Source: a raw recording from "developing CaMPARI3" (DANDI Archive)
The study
To develop CaMPARI3, the authors expressed CaMPARI1 and candidate variants in mice with viral vectors and compared them by two-photon imaging of the living visual cortex. CaMPARI is a calcium sensor that violet light converts permanently from green to red while calcium is high; its fluorescence also dims reversibly when it binds calcium.

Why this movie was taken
It is one of many recordings made to compare variants. It shows CaMPARI1 variant 9, delivered by retro-orbital injection of a PHP.N-capsid virus, in mouse phpV9-6 (P60), about 110 µm deep, imaged at 950 nm during visual stimulation; stimulus type and timing are not stored. Left: fluorescence (darker when calcium rises). Right: same area, fall below each pixel's 85th percentile in this clip, in noise units (1 black, 10 white), so dimming is white. The clip runs 0 to 59.6 s, 150 frames 0.4 s apart, each averaging 12 raw frames. It is a 172x172 px crop of a 512x512 field, enlarged 2-fold, smoothed, placed using the authors' traces to favour local dimming, so not a random sample. Motion and bleaching are uncorrected; flickering mottle is noise, and movement, bleaching, stray light or vessel shadows can also show. No scale; orientation may be rotated or mirrored.

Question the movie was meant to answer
Does the sensor's fluorescence change in this area during visual stimulation, and if so where, when and for how long?

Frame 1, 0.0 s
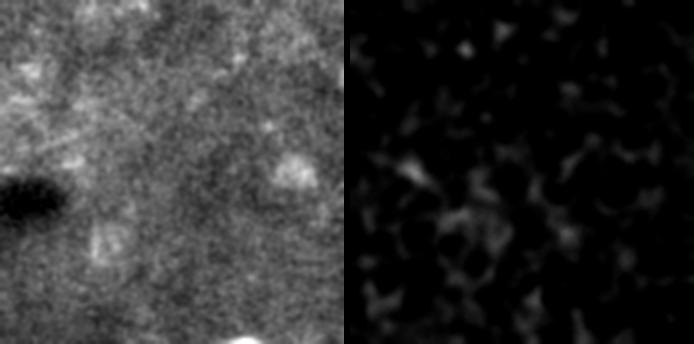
This is the upper visual cortex of a living mouse, where neurons carry CaMPARI1 variant 9 in their cell bodies and in the neuropil, the felt of dendrites and axons between them. At about 110 µm, the plane probably lies near the border of layers 1 and 2. When visual input drives a neuron to spike, voltage-gated channels let calcium in. Calcium binds the sensor's calmodulin part and dims its fluorescence, which recovers as pumps and exchangers clear the calcium. The recording asks whether stimulation evokes such dimming, and whether it stays in single cells or spreads through the neuropil.

Two likely somata stand out: a compact bright one and a fainter, ring-like one, as expected if the sensor is largely kept out of the nucleus. Diffuse neuropil signal fills the space between them, with a few bright spots and thin processes. The sharply dark oval excludes sensor and is probably a blood vessel.

At this moment no cell shows a clear calcium rise. The dimming map holds only weak, scattered patches, and neither soma lights up as a whole. The strongest patch lies on a bright process beside the vessel, where slight tissue movement could mimic dimming; one frame cannot separate these.

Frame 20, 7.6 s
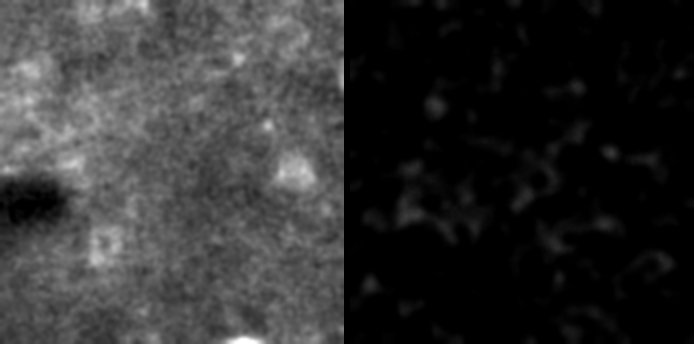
The neurons and neuropil stay near their calcium baseline for most of these first 7.6 s, apart from one brief dip shared by the whole area. From about 4.0 to 5.6 s, centred on 4.8 s, the average signal falls by about 4% of its height above the vessel's dark level, then recovers. It is broader than the opening mottle and reaches every part of the neuropil. Synaptic input loading many fine processes with calcium could do this, but so could a change in overlying blood or in illumination. The tissue does not move sideways, so movement is an unlikely cause.

The somata do not respond separately. The compact soma dims by about 6% at 4.8 s, like the neuropil around it, and the ring-like soma does no more than its surroundings. The other weak patches change place from one sampled moment to the next. The patch on the process beside the vessel faded within about a second, which gives no support for sustained calcium entry there.

The ring-like soma now shows a clearer dark centre, supporting a sensor-poor nucleus, and a third, fainter ring, probably another neuron, is visible in the upper neuropil. Either no effective stimulus has arrived yet, or the shared dip is the only response large enough to detect.

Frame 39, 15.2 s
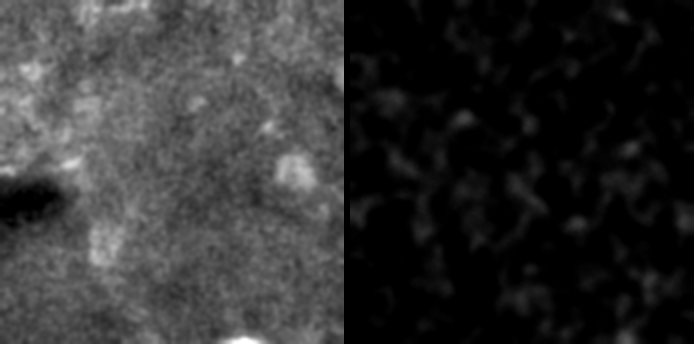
The neuropil dims together three more times between 7.6 and 15.2 s, each time for about a second. The clearest dip, at 8.4–8.8 s, takes away about 5% of the signal in all parts of the area and has mostly recovered by 10.0 s; two weaker ones, about 2% each, follow near 12.0 and 14.4 s. With the dip near 5 s, they come 2–4 s apart. Repeated volleys of synaptic input could load many fine processes with calcium this way. A shared optical cause remains just as possible: in mouse visual cortex, a calcium-insensitive protein imaged by two-photon microscopy also dims during grating stimuli, apparently because overlying blood absorbs light (PMC12119086).

Neither soma stands out from its surroundings during these dips, so there is no sign that either cell responds on its own. By 15.2 s the ring-like soma has lost its clear dark centre, while the compact soma looks more ring-like. Calcium-driven dimming should show as loss of signal across the cytoplasm, and the tissue holds its position, so noise is the simplest reason for these small changes of outline. Any stimulus delivered so far has evoked no sustained, cell-specific response here.

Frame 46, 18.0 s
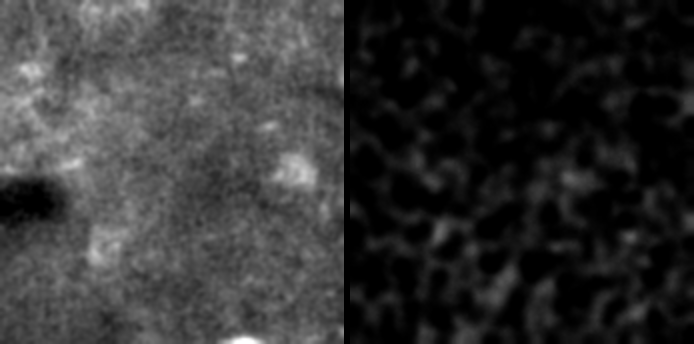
The neuropil starts another shared dimming, the deepest so far. After an especially quiet spell around 16–17 s, its signal falls by nearly 6% between 16.8 and 18.0 s. The dimming map is strongest level with and below the vessel, but the fall from 16.8 s is much the same above and below, about 3–7% everywhere, so it is not confined to that half. If calcium is the cause, many dendrites and axons are probably taking it up together, as synaptic input and presynaptic spikes open calcium channels. An even fall across the area also fits a change in overlying blood or in illumination.

The ring-like soma dims somewhat more than its surroundings, about 8% against 5% at 18.0 s, with the strongest patch at its edge. That could be a small spike-driven calcium rise, but a difference this size is close to what noise produces. The compact soma dims only about as much as the neuropil around it.

The tissue does not shift sideways as the signal drops, so movement explains the fall poorly. Persistence or further growth, especially in one cell, would favour a neural response.

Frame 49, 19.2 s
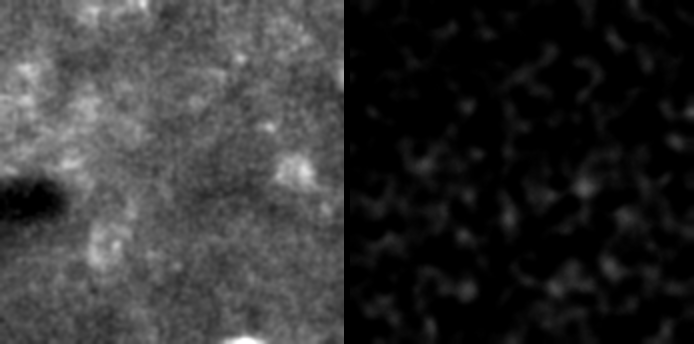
The neuropil does not sustain the shared dimming that peaked at 18.0 s. The broad dimming has thinned by 18.8 s and is weaker still at 19.2 s, although only about 40% of the lost signal has returned. A calcium load in many processes, cleared over a second or more, would look like this, and so would a passing change in overlying blood or in illumination.

Two small spots of neuropil stay dimmed from about 18.4 s: one between the compact soma and the vessel, the other below that soma. Either could be a dendrite or axon cluster holding calcium, but both are faint, and the first lies by a thin dark streak that may be a capillary or its shadow, where blood flow could dim the signal.

Neither soma dims more than its surroundings. The ring-like soma, which had fallen slightly further than its neighbours at 18.0 s, recovers by 19.2 s to about 3% below baseline, so any extra calcium there was brief. Its dark centre returns and the faint upper ring reappears; the tissue has not moved, so noise alone could account for those outlines.

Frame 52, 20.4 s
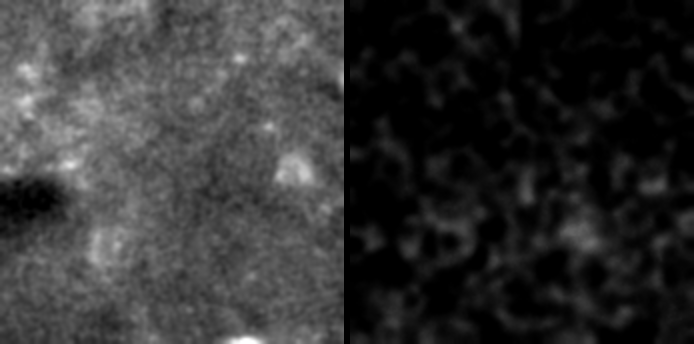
The neuropil is starting another shared dimming, and a cell body may be joining in. By 20.4 s dimming has become more widespread in the half of the area level with and below the vessel. Its strongest patch, in the neuropil between the two somata, began as a faint band at 20.0 s and then broadened to about the size of a cell body. No cell outline is visible there, so if real it probably reflects dendrites and axons taking up calcium together.

The ring-like soma now carries a faint ring of dimming around an undimmed centre, and its signal is about 8% below baseline against 6% around it. Calcium rising in sensor-filled cytoplasm around a sensor-poor nucleus would look like this, though the excess is small enough for noise. The compact soma looks dimmed mainly along its lower margin, but averaged over the cell it has lost nearly 7%, little more than its surroundings, so a change shared with the neuropil fits better than a response of its own.

The small dimmed spots seen at 19.2 s have mostly faded or shifted, which weakens the case for lasting calcium there. Only persistence would set the new signal apart from the earlier dips.

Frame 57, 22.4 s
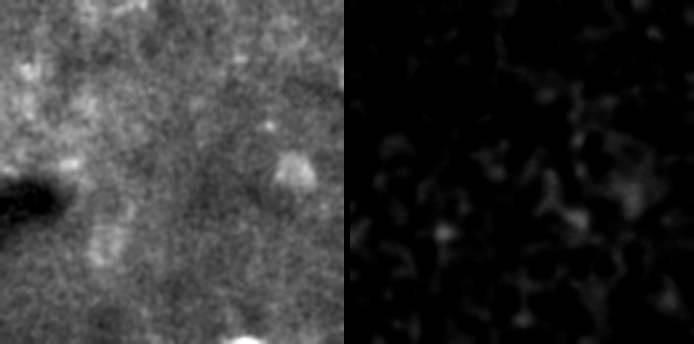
The neuropil's shared dimming peaks at about 20.8–21.2 s and then subsides. By 22.0 s most of the area has returned toward baseline. If calcium caused it, a brief synaptic volley followed by clearance would fit.

The ring-like soma gives the clearest candidate somatic response so far. Its ring of dimming is complete at 20.8 s, and although the pattern becomes patchy, the cell as a whole stays about 11% below baseline at 21.2 s and 9% at 21.6 s, while the neuropil around it recovers from 8% to under 6%. It reaches baseline later than its neighbours, leaving a spot inside its rim at 22.0–22.4 s. A modest spike-driven calcium load that is cleared more slowly would look like this. The tissue does not move over these frames, which weakens movement as the cause, though the excess remains near the noise.

The compact soma also dims as a whole, by almost 9% at 21.2 s, slightly more than the 6–7% around it, and recovers slowly. So both cells share much of the neuropil's dip, through calcium or an optical change affecting everything in view. One neuropil patch between the somata shrinks but persists from 20.4 to 22.4 s, perhaps a dendrite or axon cluster still holding calcium.

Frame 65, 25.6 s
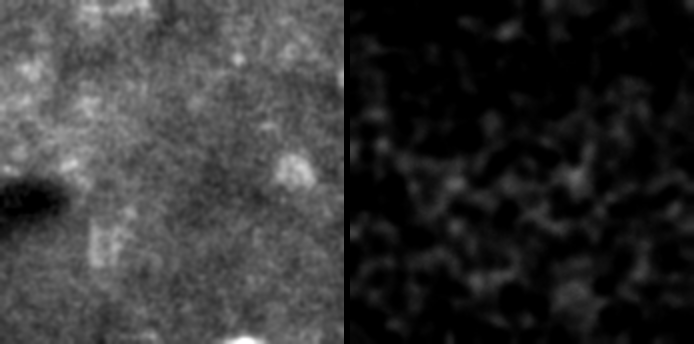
The neuropil first returns close to its calcium baseline, then starts another shared dimming. The patch between the somata lingers and changes shape until about 23.6 s, then weakens to faint remnants by 24.0–24.4 s. If it was calcium held in dendrites or axons, it has largely cleared. Both somata recover over the same seconds, the ring-like one to within 2% of baseline by 24.0 s, so neither held a sustained response.

At 25.2 s, weak dimming reappears across the neuropil, and by 25.6 s the signal has dropped by nearly 5% in under a second. The map again shows it mainly level with and below the vessel, but the upper neuropil is falling too. Its return after the episodes near 18 and 21 s could mean repeated synaptic volleys loading many fine processes with calcium, though a change in overlying blood or in illumination remains possible. A small spot of stronger dimming appears at 25.6 s between the vessel and the compact soma.

The ring-like soma falls by about 7% and the compact soma by about 4%, neither more than its surroundings, so neither shows a response of its own yet.

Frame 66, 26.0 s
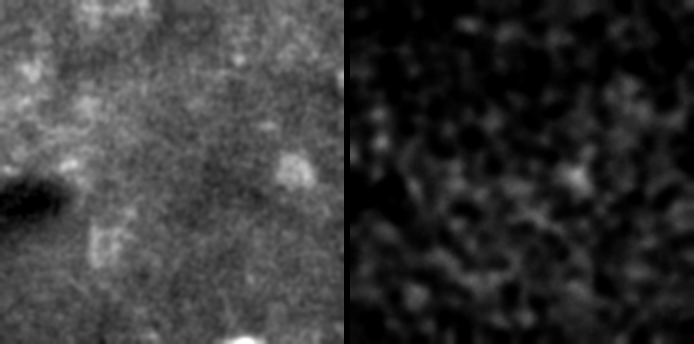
The neuropil's shared dimming keeps strengthening rather than fading, and by 26.0 s it is the deepest so far, nearly 8% below its level at 24.8 s. One small patch stands out within it, between the vessel and the compact soma and nearer the soma. This patch was already present at 25.6 s, and by 26.0 s it is brighter on the dimming map and somewhat broader, without moving; its signal falls by about twice as much as that around it. If calcium is the cause, a cluster of dendrites or axons there is probably taking it up faster than pumps clear it. The patch has no cell outline in the fluorescence, and it lies in a darker zone of neuropil where a spot was also dimmed at 18–19 s, so a capillary or its shadow remains possible.

The dimming now covers the neuropil above the vessel's level as well, fitting either widespread synaptic drive or a shared change in blood or brightness.

Both somata dim along with it, the ring-like one by about 9% and the compact one by 7%, but neither by more than its surroundings, so there is no separate somatic response at this moment. The tissue holds its position, so movement does not explain the fall.

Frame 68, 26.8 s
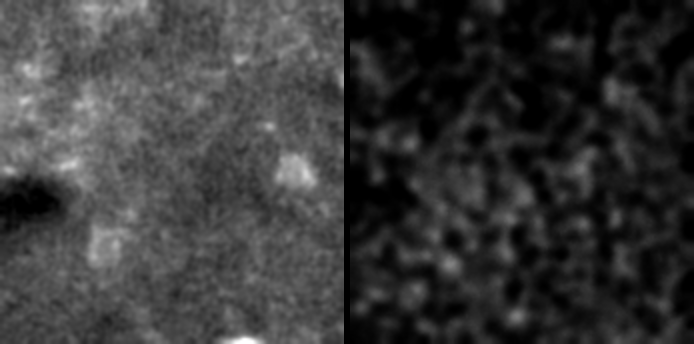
The neuropil's shared dimming spreads over the whole area and reaches its greatest depth so far, while the local patch near the compact soma fades. At 26.4–26.8 s the signal is about 9% below its level at 24.8 s, well beyond the episode around 20–21 s, and it is holding rather than rebounding. If calcium is responsible, many dendrites and axons are still loaded, which would take continuing synaptic drive or slow release of calcium by the sensor. A rise in overlying blood volume or a fall in illumination could also produce such a plateau. The vessel itself, with almost no sensor signal to lose, hardly darkens, so a drop in stray light is unlikely.

The patch by the compact soma holds its place at 26.4 s but is weaker and more diffuse by 26.8 s, so any extra calcium there lasted only about a second.

Both cell bodies dim as a whole with the neuropil. The compact soma loses about 8% and the ring-like soma about 10%, each close to or below the fall around it, so neither shows a response of its own. The ring-like soma gains a stronger spot at its lower edge at 26.8 s. The tissue has not moved.

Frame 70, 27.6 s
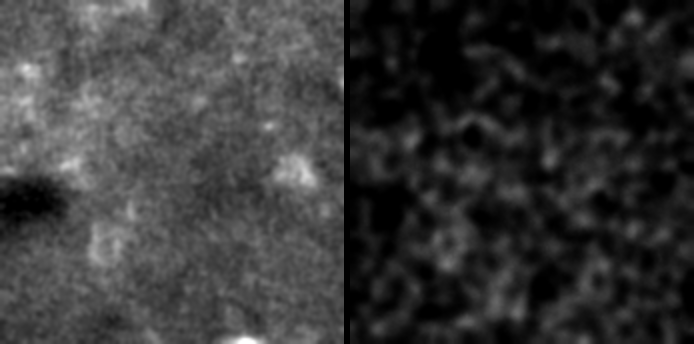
The ring-like soma begins to separate from its surroundings while the neuropil as a whole stays near its deepest dimming. Across the area the signal has barely recovered by 27.6 s, but close around this cell the dimming eases from about 11% to 8%, whereas the soma deepens to almost 12%. The dimmed spot on its lower edge holds its place through 27.2 s, and by 27.6 s a ring of dimming joins it around a less dimmed centre. That fits calcium entering sensor-filled cytoplasm around a sensor-poor nucleus, perhaps during a few spikes. It repeats the pattern seen at 20.8 s, late in another neuropil episode, so this neuron may be sharing the local synaptic drive.

The evidence is still weak, because most of the soma's dimming is shared with the neuropil and patches elsewhere are equally strong. The tissue does not move, so a shift of the cell explains the ring poorly.

The compact soma dims by 6–7%, less than the 10% or so around it, so it gives no sign of calcium entry of its own.

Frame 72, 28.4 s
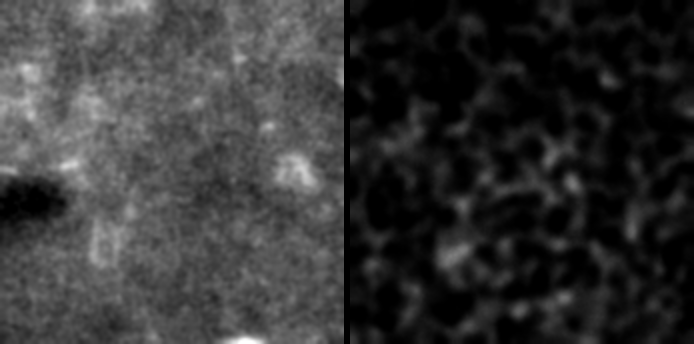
The ring-like soma now gives the best evidence so far for calcium entering a single cell. Its ring of dimming fills in by 28.0 s to a patch about the size and shape of the cell body, the strongest cell-sized local dimming yet, then shrinks by 28.4 s to a band across its lower half. At 28.0 s the soma is 12–13% below baseline against 8% around it. The neuropil is still deeply dimmed at 28.0 s and recovers clearly only at 28.4 s, so about two-thirds of the soma's fall may be shared. The remaining third could be a few spikes loading the cell with calcium, probably with some signal from cytoplasm above or below the nucleus adding to the filled centre.

The excess is small, and patches of neuropil elsewhere show similar falls. The tissue holds its position, so a sideways shift is not the cause, and nothing else in the image suggests a change of focus.

In the darker neuropil between vessel and compact soma, one small dimmed spot persists from 27.6 s and a second from 28.0 s. They may be processes holding calcium, or effects of a capillary. The compact soma remains 7–8% dimmed, in step with its surroundings.

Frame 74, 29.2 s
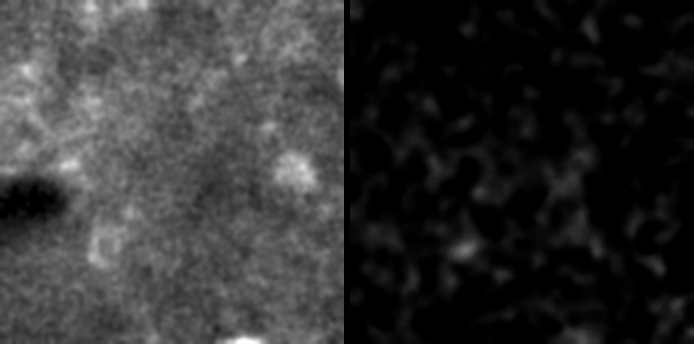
The neuropil recovers most of the way to its calcium baseline, while the ring-like soma lags behind. By 29.2 s its surroundings are about 3% below baseline and the soma still about 8%. On the map its dimming narrows at 28.8 s to a short band and by 29.2 s to a small spot on the side facing away from the vessel, but the cell as a whole remains dim. A spike-driven calcium load, gradually removed by pumps and exchangers, would fit and slightly strengthens the case for a local response. Slow release of calcium by the sensor could prolong it, as CaMPARI1 unbinds calcium more slowly than its successor (PMC6202339), though this variant's kinetics are not known here.

The spot on one side probably marks where the signal still clears the noise, since cytoplasmic calcium usually evens out across a soma within a fraction of a second. Some neuropil patches recover equally late, so the lag is suggestive rather than proof.

The compact soma gives a useful comparison: it recovers with the neuropil, to within 2% of baseline by 29.2 s. The two small spots near it have faded into weak, diffuse dimming, so neither shows lasting calcium.

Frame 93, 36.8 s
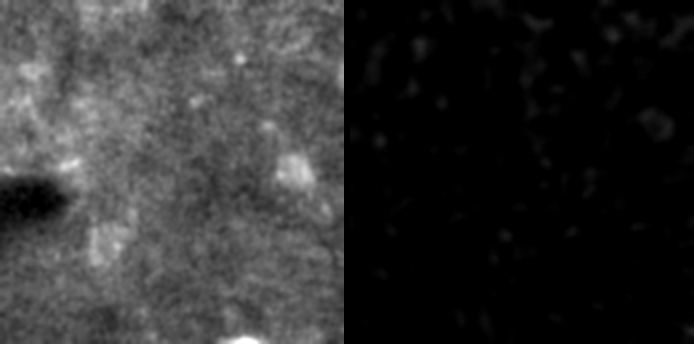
The neurons and neuropil settle back to baseline, and this is one of the calmest stretches so far. The ring-like soma is the last to recover: it is still about 4% below baseline at 30.4 s, when only weak streaks cross it and its surroundings are within 2%, and it is close to baseline by 31.6 s. It therefore stayed dimmer than its neighbours for roughly 3 s, from about 27.2 s to 30 s. Pumps and exchangers clearing a modest calcium load would fit. The neuropil's deeper part of the episode ended about a second earlier, so a change shared by the whole area explains the start of the soma's dimming better than its slow end.

The soma's dark centre later blurs again, clearly so by 36.8 s, while its dimming stays negligible. Noise can evidently alter this outline without a measurable calcium signal.

In the neuropil between the somata, faint patches appear at 31.6, 32.8 and 35.6 s, but they change shape and are no stronger than the mottle. The compact soma stays bright and undimmed, and the area as a whole is brightest at the end of this stretch. No new stimulus response is detectable.

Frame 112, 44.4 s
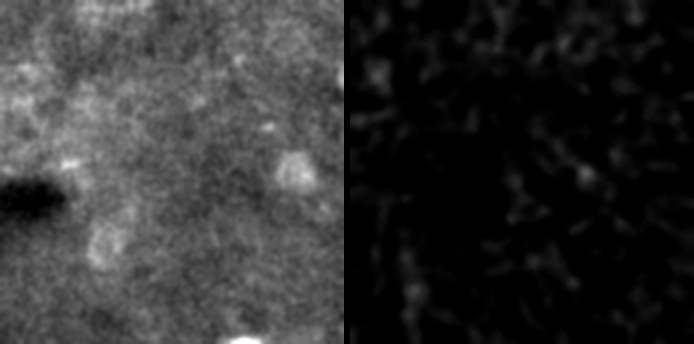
The neuropil leaves its calm baseline and becomes weakly dimmed again, but no cell body joins in. One small dip shared by the area, under 3%, comes at 38.4–38.8 s and has recovered by about 40 s. Faint patches then become more widespread at 42.0 s, and by 43.2 s the map favours the upper neuropil. That region is now lower than earlier in the clip, a gradual fall that slow bleaching or drift explains better than brief synaptic calcium entry, although scattered input could add to it.

At 44.4 s, one spot stands out in the darker neuropil between the vessel and compact soma, at the end of a faint diagonal streak. It is already visible at 44.0 s, and it lies close to where a patch dimmed at 26 s and a spot at 18–19 s. A process that repeatedly takes up calcium would fit, but so would a capillary whose flow varies. A second spot lies on a streak beside the ring-like soma and is too new to judge.

The ring-like soma regains its dark centre and the compact soma looks rounder, yet the ring-like soma is at baseline and the compact one no dimmer than its surroundings, so noise explains these outlines better than spiking.

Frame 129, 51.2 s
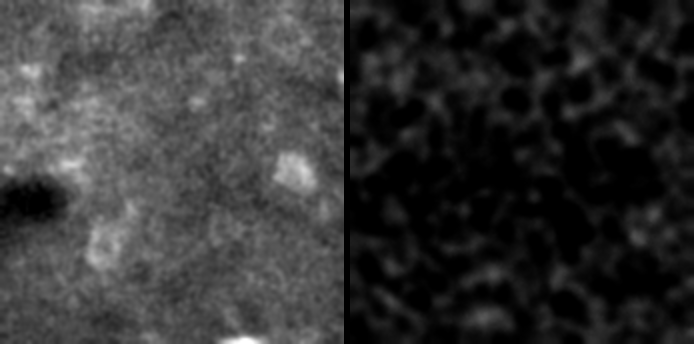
The neuropil goes through two more shared dips of about 4%, one centred on 45.2 s and another under way at 51.2 s, with a partial recovery between them that is fullest around 49.2 s. The map leaves a calmer band level with the vessel and compact soma, but that band falls by a similar amount, so the dips are not confined above and below it. Diffuse synaptic calcium entry could do this, as could changes in overlying blood or in illumination. Bleaching cannot explain dips that recover, though it may contribute to the slow darkening of the upper neuropil.

The most distinct local event is a patch in the upper neuropil, about the size of a cell body, that dims from 47.2 to 48.4 s, by up to about 10% relative to the area, and is gone by 49.2 s. No cell outline is clear there, so it could be a dendrite cluster, a cell out of focus or noise. The spot between the vessel and compact soma fades after 45.6 s and reappears only weakly at 48.8 s.

Two small dimmed spots lie across the ring-like soma at 46.8 s, with an edge patch left by 48.0 s, but averaged over the cell it dims no more than its surroundings. The compact soma dips by about 7% at 45.2 s, little more than the neuropil around it. Neither shows convincing spiking.

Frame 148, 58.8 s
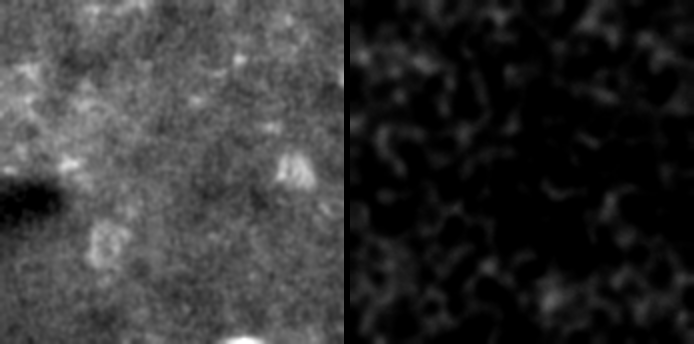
The neuropil keeps dimming and recovering as the clip nears its end, with no lasting calcium response. The dip already under way bottoms at 51.6 s and has lifted by 53.6 s, a weaker one of about 2% comes at 54.4–54.8 s, the area is calm at 56.4 s, and a further fall is under way by 58.8 s. Brief, shared synaptic calcium entry is possible, as are changes in overlying blood or in illumination. The recoveries show that bleaching does not cause the dips, but the upper neuropil never regains its early brightness, so some bleaching or slow drift probably underlies them.

The ring-like soma carries a faint patch of dimming at 52.0–52.4 s, extending into the neuropil beside it, when the cell is about 7% below baseline against 5% around it. By 53.6 s only spots near its edges remain. A small spike-driven calcium load is conceivable, but an excess this small and brief is within the noise. The compact soma dims by no more than about 3%, less than its surroundings at 54.8 s. Across the clip so far, the candidate around 27–30 s in the ring-like soma remains the most sustained somatic signal, and it is still unproven.

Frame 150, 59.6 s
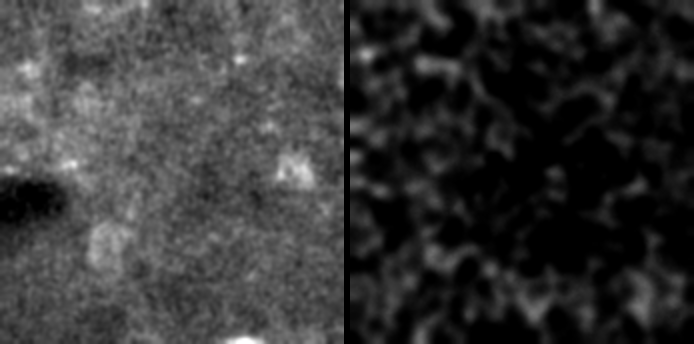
The neuropil is in another shared dip as the clip ends. The fall that was under way at 58.8 s deepens to 59.6 s, to about 5% below the level near 57 s, with the strongest dimming around the vessel, in the upper neuropil and below both somata. Synaptic calcium entry into many dendrites and axons would fit, but so would a change in overlying blood or in illumination. The map looks stronger here partly because noise is less smoothed at the very end of the clip: the dip is no deeper than the one at 51.6 s.

In the ring-like soma, a curved band of dimming grows across the lower half, but the cell as a whole falls by about 6%, slightly less than its surroundings, so it shows no response of its own. The compact soma, which looks more notched, falls by only about 3%. The tissue has not moved, and the noisier last frame is enough to explain the altered outlines.

The clip stops before recovery can be tested. Overall, it shows repeated neuropil dimming of about 2–9% shared by the whole area, mostly lasting one to two seconds and once about three, and one uncertain somatic candidate around 27–30 s. Without stimulus times, none can be called a visual response.

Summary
Neurons in upper visual cortex carry CaMPARI1 variant 9 in their cell bodies and in the neuropil of dendrites and axons. Spikes or synaptic input let calcium in, the sensor binds it and dims, and fluorescence recovers as pumps and exchangers clear the calcium.

The whole area dimmed together again and again: near 5, 8.8, 18 and 21 s by about 4–6%, more weakly near 12 and 14.4 s, and most deeply from 25.6 to 28.7 s, by about 9% of the signal above the vessel's dark level. Most dips lasted one to two seconds, the deepest about three. After a calm stretch around 30–37 s they returned, at 45.2, 51.6 and 54.8 s, and one was in progress at 59.6 s. They affected all parts of the area, while the upper neuropil also darkened slowly.

Both main somata took part. The compact soma dimmed by 8–9% at about 21 and 26.4 s, in step with its surroundings. The ring-like soma dimmed slightly more than its surroundings around 21–22 s and 27–30 s, and recovered later. The tissue did not move sideways measurably, so movement is an unlikely cause.

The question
The movie answers this only partly. Sensor fluorescence does fall, briefly and reversibly, across the whole area, most of all at 25.6–28.7 s. The best cell-specific candidate is the ring-like soma, which at 28.0 s was 12–13% below baseline against 8% around it, and at 29.2 s about 8% against 3%. That excess is small, and some neuropil patches did as much. Shared dimming is not proven to be calcium, because a change in overlying blood, in illumination or perhaps in focus would look alike. Without stimulus times, the movie cannot show whether any dimming was visually evoked.

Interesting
1. The dimming was shared by neuropil and cell bodies, often with 2–4 s between dips in the first 21 s. Neuropil activity in mouse visual cortex is coherent over at least 200 µm (PMC5519560), so synaptic volleys are plausible. However, calcium-insensitive GFP also dims there during gratings, probably through light absorption by blood (PMC12119086). Confidence in the dips is high, in their cause low. Stimulus, running and pupil records with a calcium-insensitive reference protein would separate these.

2. The ring-like soma lagged behind the neuropil after the episodes at 21 and 26–28 s, whereas after the second one the compact soma recovered with it. The neuron may have spiked when local input was strong and cleared its calcium slowly. Confidence is low. Repeated stimulus trials and simultaneous cell-attached recording would test it.

3. A small spot of neuropil between the vessel and the compact soma dimmed at about 18.4, 26.0 and 44.4 s, at 26 s roughly twice or more as deeply as the area around it. It may be an active dendrite or axon cluster, or a capillary with varying flow. Confidence is low, since other spots of this size reached similar extremes by noise. A vessel dye and a z-stack would show what lies there.

